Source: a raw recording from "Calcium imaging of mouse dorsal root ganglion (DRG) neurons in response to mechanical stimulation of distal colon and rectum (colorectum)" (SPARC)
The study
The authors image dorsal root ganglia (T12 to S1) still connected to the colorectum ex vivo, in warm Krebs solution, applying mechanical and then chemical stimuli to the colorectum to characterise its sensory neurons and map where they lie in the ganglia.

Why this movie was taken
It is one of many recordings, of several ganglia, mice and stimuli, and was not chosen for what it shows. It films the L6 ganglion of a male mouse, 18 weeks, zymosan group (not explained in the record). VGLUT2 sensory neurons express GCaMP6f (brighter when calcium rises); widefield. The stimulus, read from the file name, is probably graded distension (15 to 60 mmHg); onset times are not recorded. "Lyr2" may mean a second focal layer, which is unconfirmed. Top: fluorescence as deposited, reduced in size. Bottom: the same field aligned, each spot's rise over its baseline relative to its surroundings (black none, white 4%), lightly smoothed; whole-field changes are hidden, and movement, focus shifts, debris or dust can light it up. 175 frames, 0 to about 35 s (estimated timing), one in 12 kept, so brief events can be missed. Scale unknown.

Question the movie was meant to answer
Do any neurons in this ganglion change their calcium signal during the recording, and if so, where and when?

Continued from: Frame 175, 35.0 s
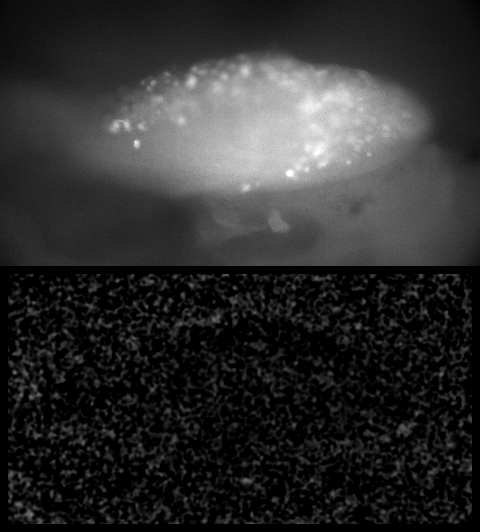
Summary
The L6 ganglion holds sensory somata, a minority of which supply the colorectum. Stretch of the gut wall opens mechanically gated channels in their endings. Spikes reaching the soma admit calcium, and GCaMP6f brightens until calcium is cleared.

Most neurons stayed at rest, while a few fired. The whole field dimmed in four steps, at about 6.1 to 10.8, 12.6 to 17.3, 18.9 to 23.8 and 25.3 to 30.5 s. These probably mark distension steps: other distension recordings of this ganglion show the same pattern, its mucosal-flow recordings show one long dim period instead, and 5 s steps at 15, 30, 45 and 60 mmHg are described for this preparation [PMC6513768]. One cell near the upper margin held a plateau from about 2.2 to 5 s, before any step. Two neighbours near the end of the soma-rich half, with a third cell on the upper margin, rose as the first step began and faded around its end. The faster neighbour and the third cell responded again, more weakly, in the second step. A strong upper-margin cell, distinct from the first responder, began at about 18.1 s, reached about 10% in the third step, went dark by 24.9 s and fired again in the fourth. One lower-margin cell gave brief bursts near 11.5, 15.3 and 29.6 s. A mid-ganglion cell was active at about 26.6 to 28.4 s. After 30.6 s the ganglion was near rest.

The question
Yes. A few neurons changed their calcium, mainly in the soma-rich half. The best evidence is the compact upper-margin signal from 18.5 to 19.7 s, still visible at 23.9 s against a quiet 0.0 s; the neighbouring pair from 6.4 to 10.7 s, seen at the same places at 17.3 s; and the lower-margin cell, whose three bursts coincide in position. The late mid-ganglion spot, the small spot near 19.7 s and the haze at the soma-rich tip are tentative. Stimulus times were not recorded, so the steps are an inference from the field's brightness. On that inference the pair and the third cell are probably stretch-driven colorectal afferents, the strong cell possibly so, and the first responder and lower-margin cell probably spontaneous.

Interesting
1. The faster cell of the pair responded less at each step, from about 3% to under 2% to about 1%, with little in the fourth. If pressure rose, adaptation or desensitisation must outweigh the stronger stimulus; a slight focus change at each step could contribute. I am fairly sure of the decline but not the cause. Repeated steps of equal pressure, and the same pressures in reversed order, would test it.

2. The lower-margin cell burst without regard to the steps, and in another recording of this ganglion it fired before the field first dimmed. This could be ongoing firing after zymosan, or an afferent from another organ. Confidence is good that it is one cell and moderate that it is spontaneous. Recording with and without block of nerve conduction, plus retrograde tracing from the colorectum, would help.

3. The strong upper-margin cell was most active in the last two steps, as a high-threshold afferent might be, but it began about 0.8 s before the third, and in a mucosal-flow recording the same place is also active. A high-threshold afferent with background firing, or intrinsic bursting, could explain this; confidence is low. Time-stamped pressure recorded with the images would separate them.

